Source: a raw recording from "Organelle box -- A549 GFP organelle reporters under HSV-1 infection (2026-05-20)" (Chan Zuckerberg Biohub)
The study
Live human lung adenocarcinoma cells (A549), each well carrying one GFP-tagged organelle marker, are filmed uninfected or infected with mCherry-tagged herpes simplex virus 1 (HSV-1) at MOI 3, on a spinning-disk confocal. The collection covers eight markers, so organelles can be compared with and without infection.

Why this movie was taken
It is one of 9 uninfected control fields (well D3) for COG8, a Golgi apparatus marker; 16 infected fields come from well C3. No virus was added here. Four panels show the same field: top left, GFP-COG8 (maximum projection, which may not span the whole cell depth); top right, label-free phase, one plane; bottom left, the viral mCherry channel, one plane, which reports infected cells; bottom right, Hoechst (DNA), one plane. There are 8 frames, every 3 h from 0 to 21 h after virus was added to the infected wells; 0.349 µm per pixel. Contrast is fixed, with gamma 0.7 on fluorescence, and the brightest parts can saturate. Bleaching, drift and focus are uncorrected. Cells can move, divide or detach unseen between frames. Fields of one well may overlap and are not independent replicates. The movie was not chosen for what it shows.

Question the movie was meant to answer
Without infection, what do the COG8-marked Golgi, the nuclei and the cell layer look like over 21 h, and does any of this change, as a baseline for the infected wells?

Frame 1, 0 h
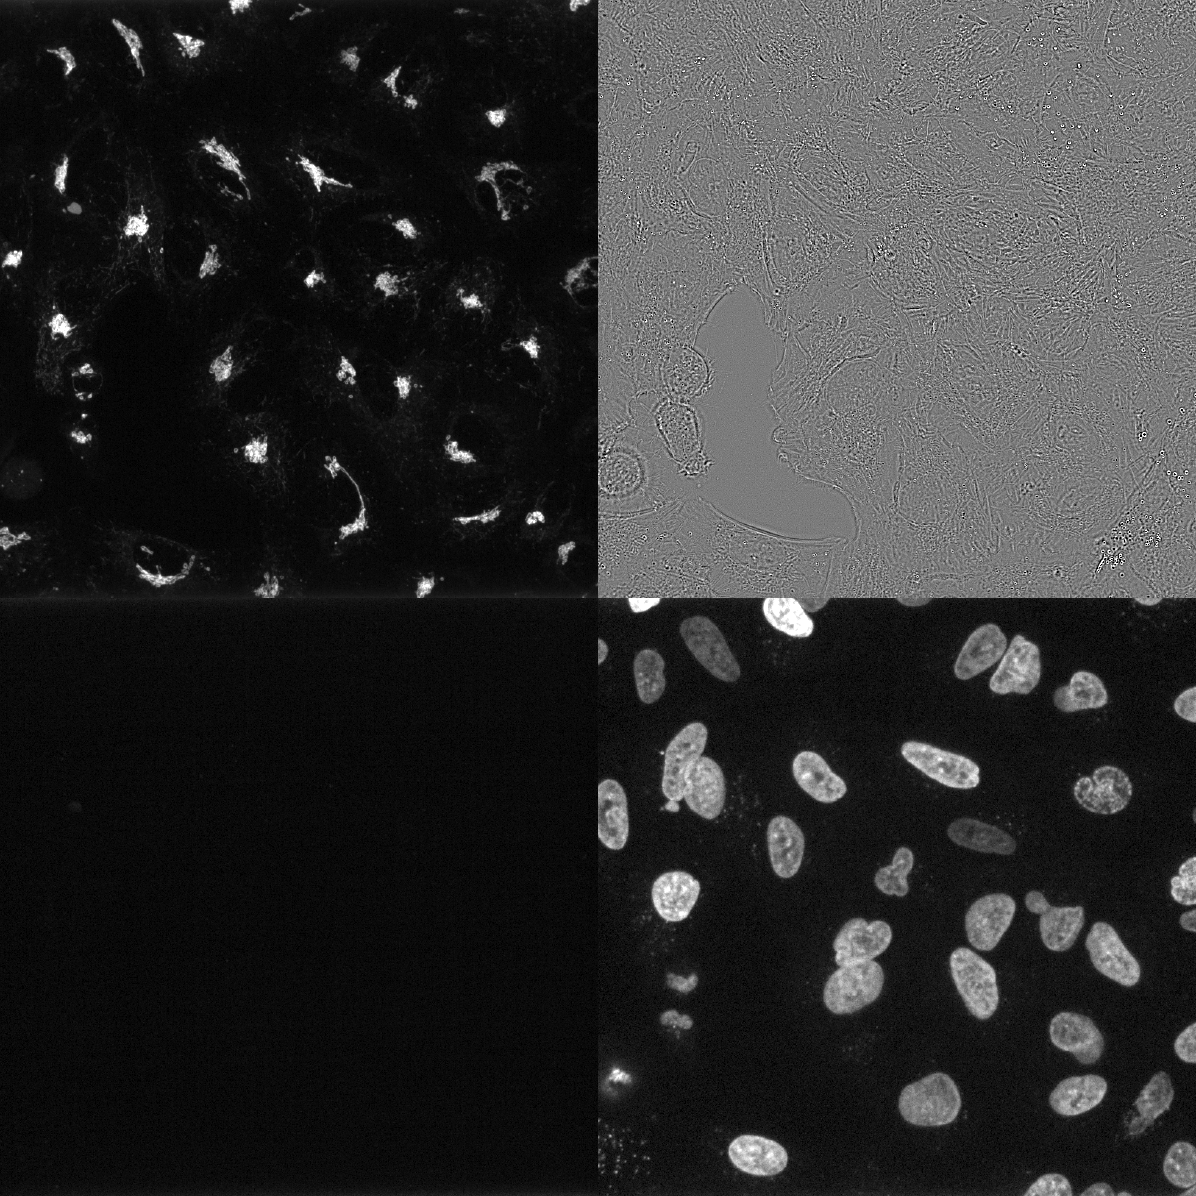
These A549 cells carry GFP on COG8, a subunit of the conserved oligomeric Golgi complex, which tethers vesicles recycling enzymes between Golgi cisternae and so keeps glycosylation in order. In interphase, microtubules and dynein normally gather the Golgi stacks into a ribbon beside the nucleus. HSV-1 processes its glycoproteins through this pathway and is known from other work to disperse the Golgi, so these uninfected cells show how much the organelle changes on its own.

At the start, most cells have a compact or ribbon-like COG8-marked Golgi near an oval nucleus with dark nucleoli; some Golgi stretch into curved arcs, and a few nuclei are lobed or budded. The cells form a flat, nearly continuous layer around one bare gap, into which they could spread.

The layer is also proliferating. Beside the gap, two rounded daughters hold small, condensed chromatin masses, consistent with telophase, and COG8 has already collected into patches in each. A nearby rounded cell has compact, bright chromatin and only diffuse COG8, as expected if its Golgi has dispersed for mitosis. Golgi dispersal alone is therefore not a sign of infection. The viral channel is essentially empty; its one faint spot coincides with a GFP blob, probably autofluorescent debris.

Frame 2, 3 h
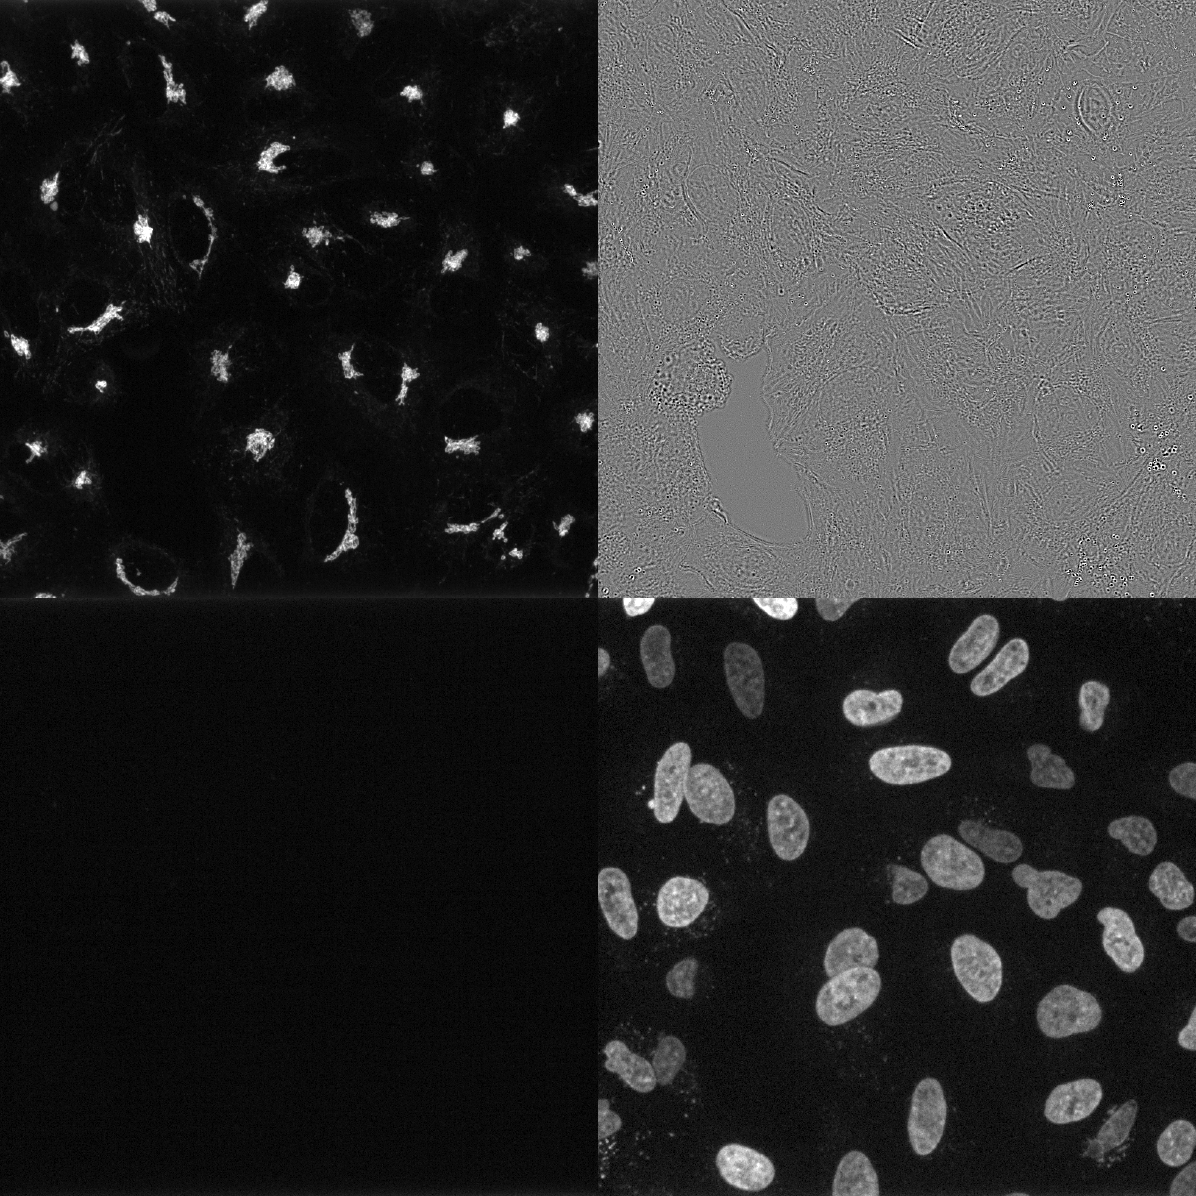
The dividing cells beside the gap have left mitosis and rebuilt their Golgi. Three interphase nuclei, each with one compact COG8 patch, now lie where four daughters would be expected. The two bordering the gap probably come from the telophase pair, whose COG8 lay on both polar and midbody sides at 0 h and has presumably merged in each. The rounded cell with diffuse COG8 is gone, and the lobed nucleus near its former place is probably one of its daughters. This supports reading its earlier dispersal as mitotic and reversible.

Another nucleus had granular chromatin at 0 h, with its Golgi opened into strands and fragments around it, so it may have been in prophase. Two small nuclei, each near a small Golgi, now lie around its position, suggesting an unseen division.

Cells have also spread into the gap, shrinking it by about 40% (from about 1,850 to 1,100 µm²). Interphase Golgi remodel too: one compact Golgi now curves along its nucleus, so an arc alone does not indicate infection. Budded nuclei persist, and no cell carries viral signal.

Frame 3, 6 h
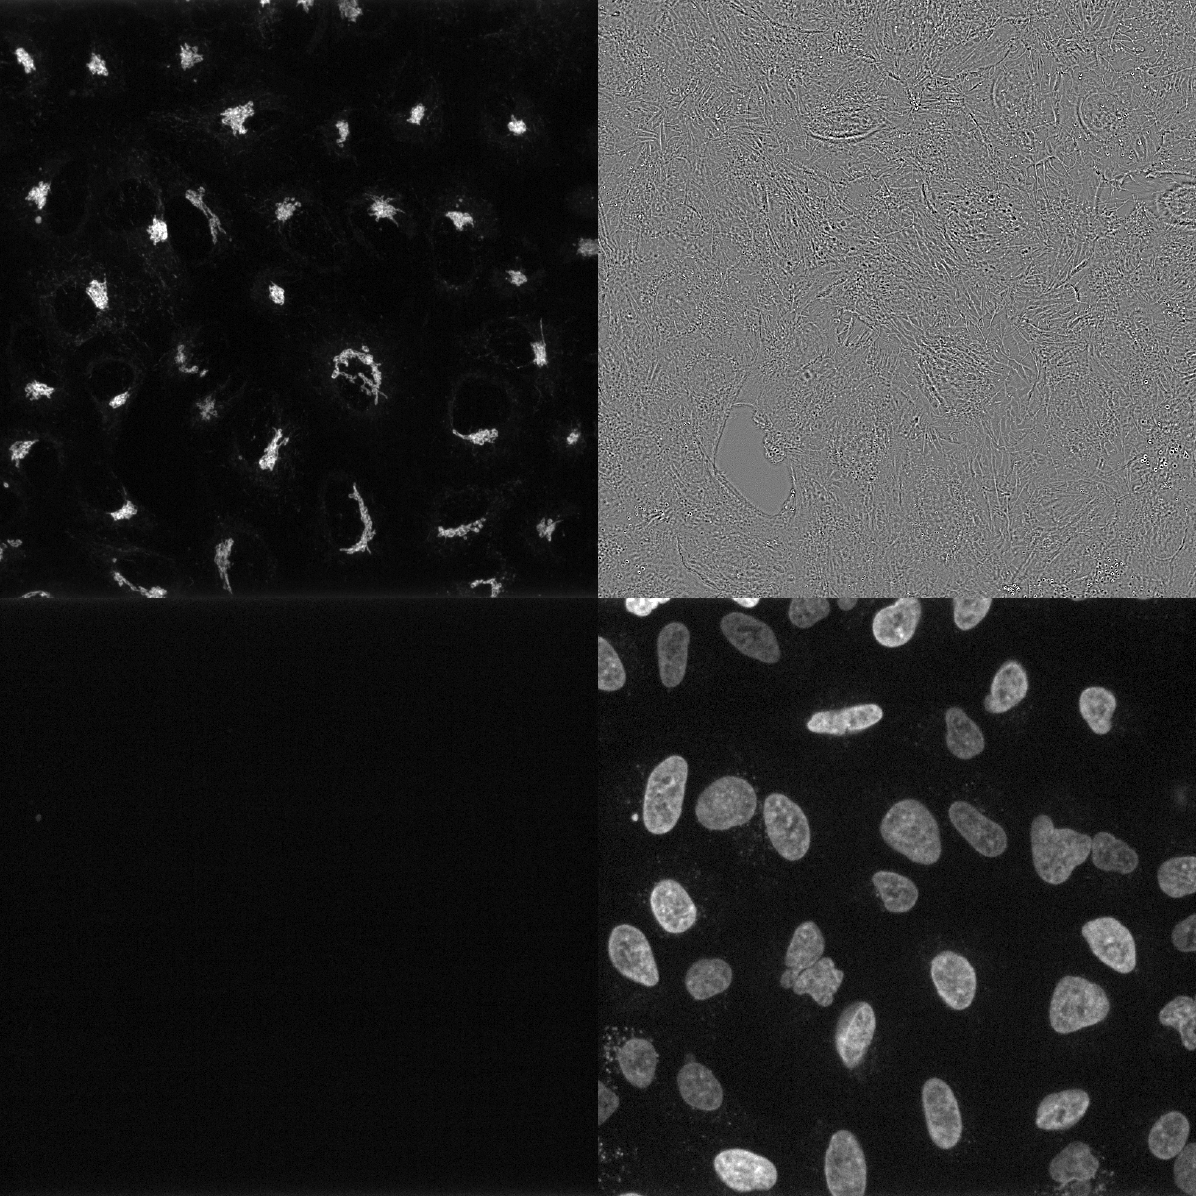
Another cell has probably divided in mid-layer, near the gap, again partitioning its Golgi. Where two nuclei overlapped at 3 h, one remains, slightly displaced, while the other seems replaced by two small nuclei, one strongly lobed, with a micronucleus-like fragment alongside. Two dim, loose COG8 patches lie nearby, replacing one compact Golgi, as expected of daughters still reassembling it. The irregular chromatin suggests faulty segregation, so nuclear distortion can also arise without virus.

At the field's edge, a refractile cell has blurred, out-of-plane DNA and lost its compact Golgi, perhaps rounding for mitosis.

Interphase Golgi remodel both ways: two pieces flanking one nucleus have become an open mesh over it, while one long arc has shortened.

The presumed telophase daughters' nuclei have enlarged, consistent with G1 growth, as thin lamellae narrow the gap. The viral channel's faint speck also appears with GFP and Hoechst, supporting autofluorescent debris rather than infection.

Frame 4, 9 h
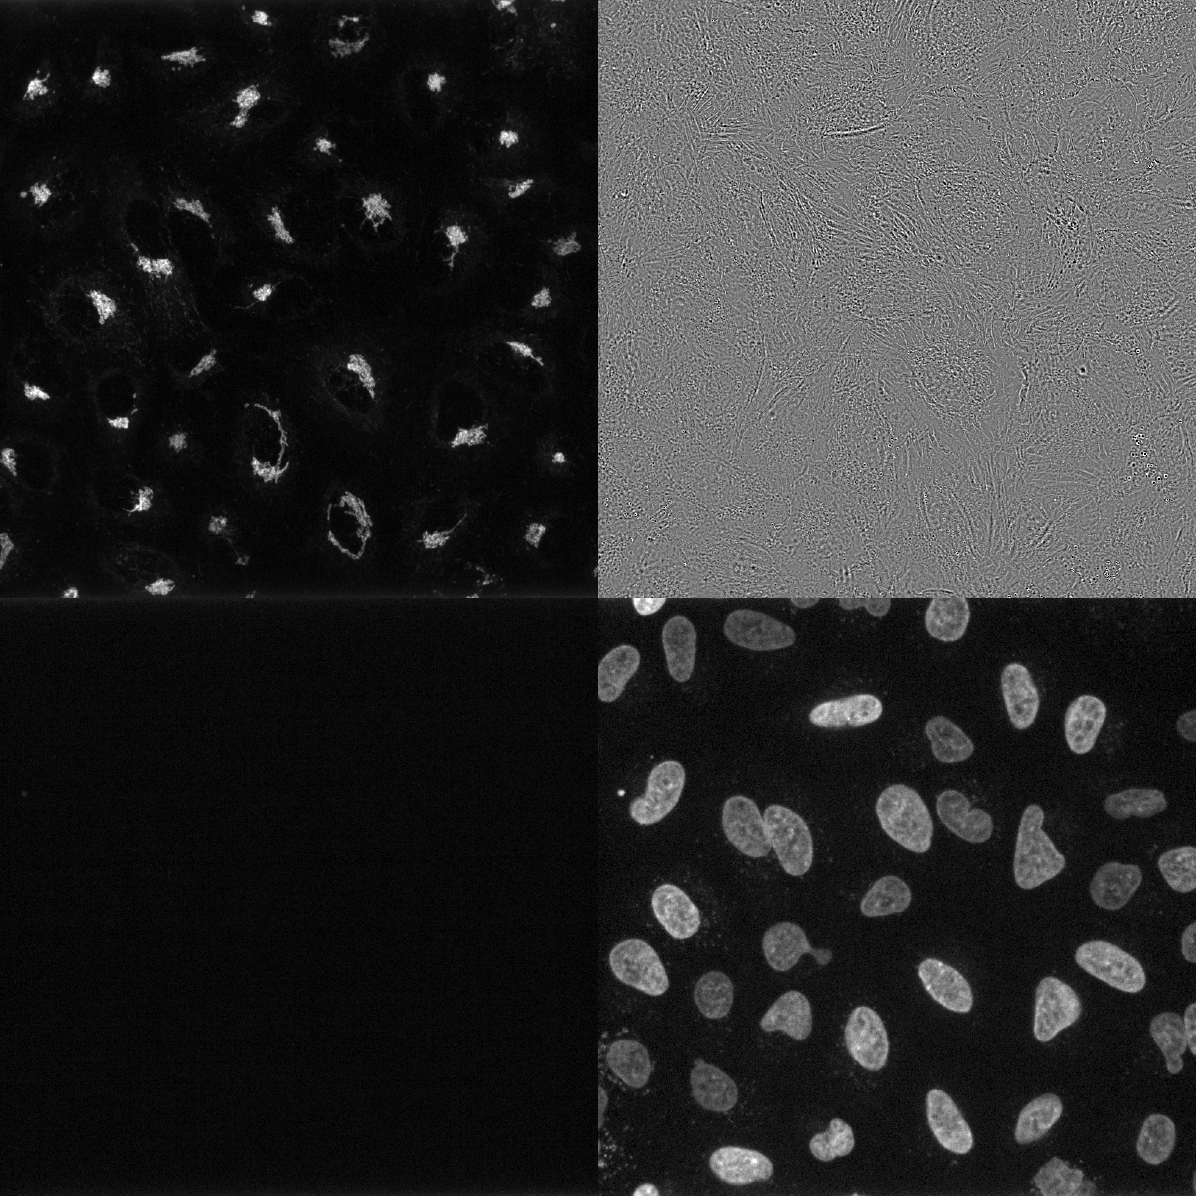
The layer has closed: the bare gap that neighbouring cells had been narrowing is now covered, giving continuous uninfected cover by 9 h.

The two irregular daughters in mid-layer have recovered much of their architecture. Their nuclei have separated and smoothed, and each has a compact COG8 patch, supporting post-mitotic Golgi reassembly. One nucleus still carries a bud on a thin stalk, possibly chromatin that segregated poorly.

The refractile edge cell is gone; two small, dim nuclei now lie near its place, one with a compact Golgi, so it probably divided. Near the former gap, a small lobed nucleus with sparse COG8 pieces has replaced a large oval one, suggesting another division, although its sister is not identifiable.

Interphase ribbons keep remodelling in both directions: the open mesh has condensed to one side of its nucleus, while a compact Golgi has extended into an arc and a neighbouring arc now nearly encircles its nucleus. The viral channel remains empty apart from the debris-like speck.

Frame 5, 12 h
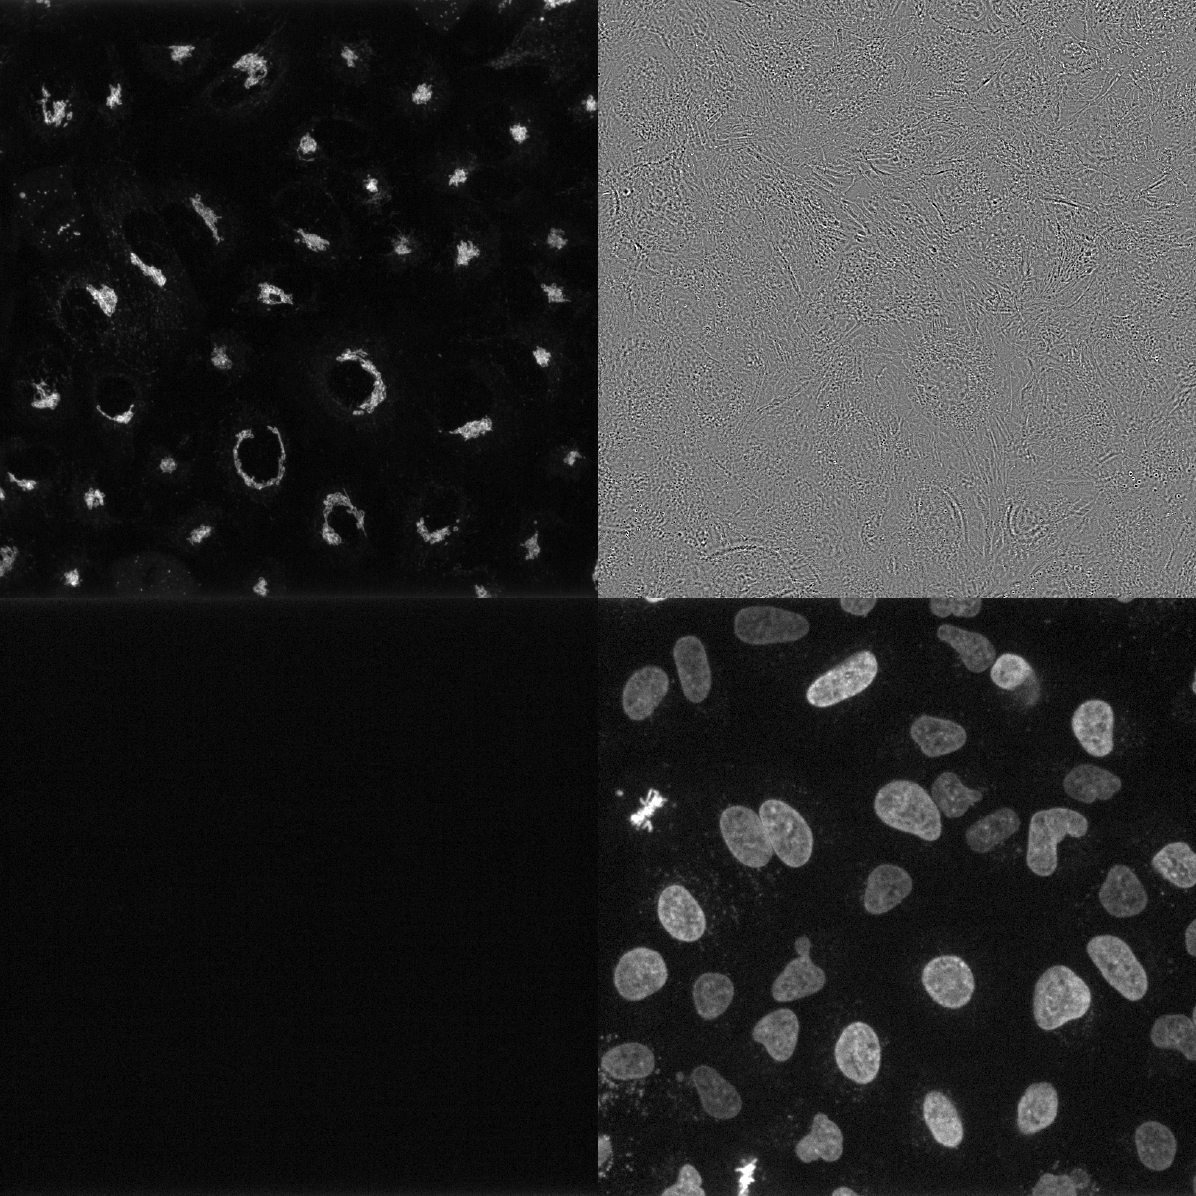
Two cells have entered mitosis and taken their Golgi apart, so this frame shows directly the dispersal that earlier notes inferred. At the field's left edge, a smooth bean-shaped nucleus has become condensed chromosomes with projecting arms, consistent with prometaphase or early metaphase. Its compact COG8 patch is now scattered puncta and short streaks. A second cell, at the lower edge, has a condensed plate-like mass, and its Golgi patch has become a diffuse haze with fine dots. Mitotic kinases are known to unlink and vesiculate Golgi stacks; the haze could be tiny vesicles, COG8 released into cytosol, or both.

Mid-layer, two small nuclei, each near a small COG8 patch, replace one cleft nucleus with a single Golgi, probably another division. Closing the gap has therefore not stopped proliferation.

Interphase Golgi keep remodelling: one compact ribbon has spread around its nucleus, and another arc is now almost a ring. The stalked nuclear bud persists without mCherry signal.

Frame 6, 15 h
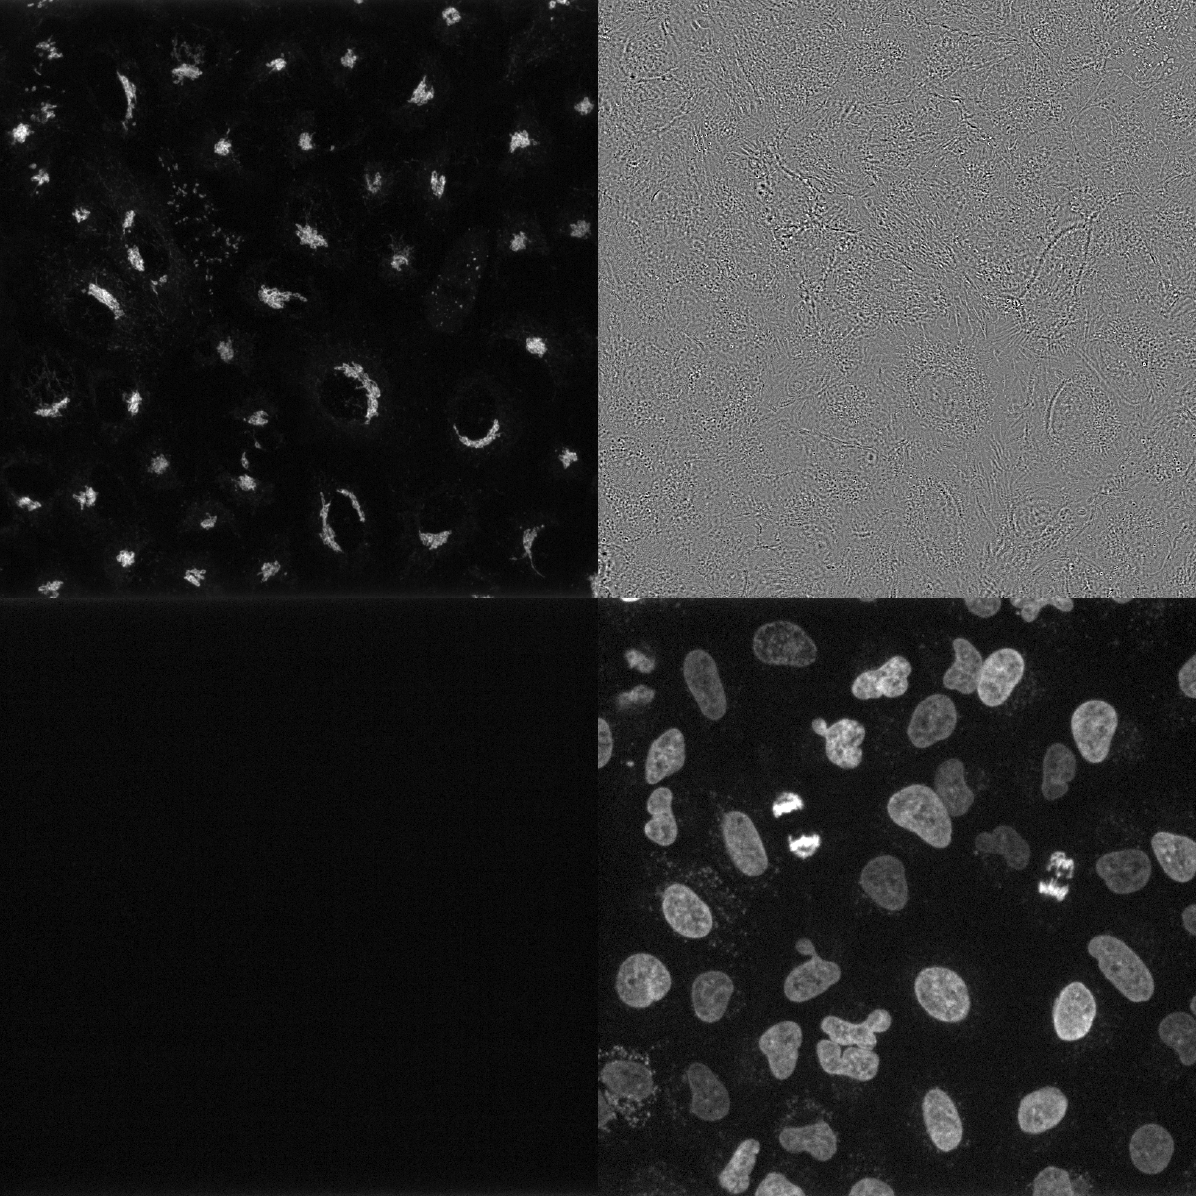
The layer goes through a burst of division, and its Golgi now show successive stages of mitotic disassembly and recovery. One cell with an L-shaped nucleus at 12 h is in anaphase, with chromatin apparently trailing between the separating sets; its compact Golgi is now only haze and fine dots. In mid-layer, a cell further along, in late anaphase or telophase, has two compact chromosome masses and discrete COG8 fragments around each, as expected if vesicles are fusing back into stacks before microtubules gather them. Further still, near a corner of the field, a cell whose Golgi was meshed over its nucleus at 12 h has become two very small nuclei, each with COG8 fragments collecting beside it.

The 12 h mitotic cells have probably finished: small nuclei and compact COG8 patches lie near both sites, supporting reversible dispersal. Two more cells probably divided unseen. One had the near-complete Golgi ring, now replaced by two COG8 patches with small pieces between them, so mitosis resets Golgi shape. Both of these daughter pairs have lobed nuclei, suggesting that lobing often follows mitosis here.

Meanwhile, one interphase Golgi has curved around its nucleus and another ring has opened. The viral channel stays empty.

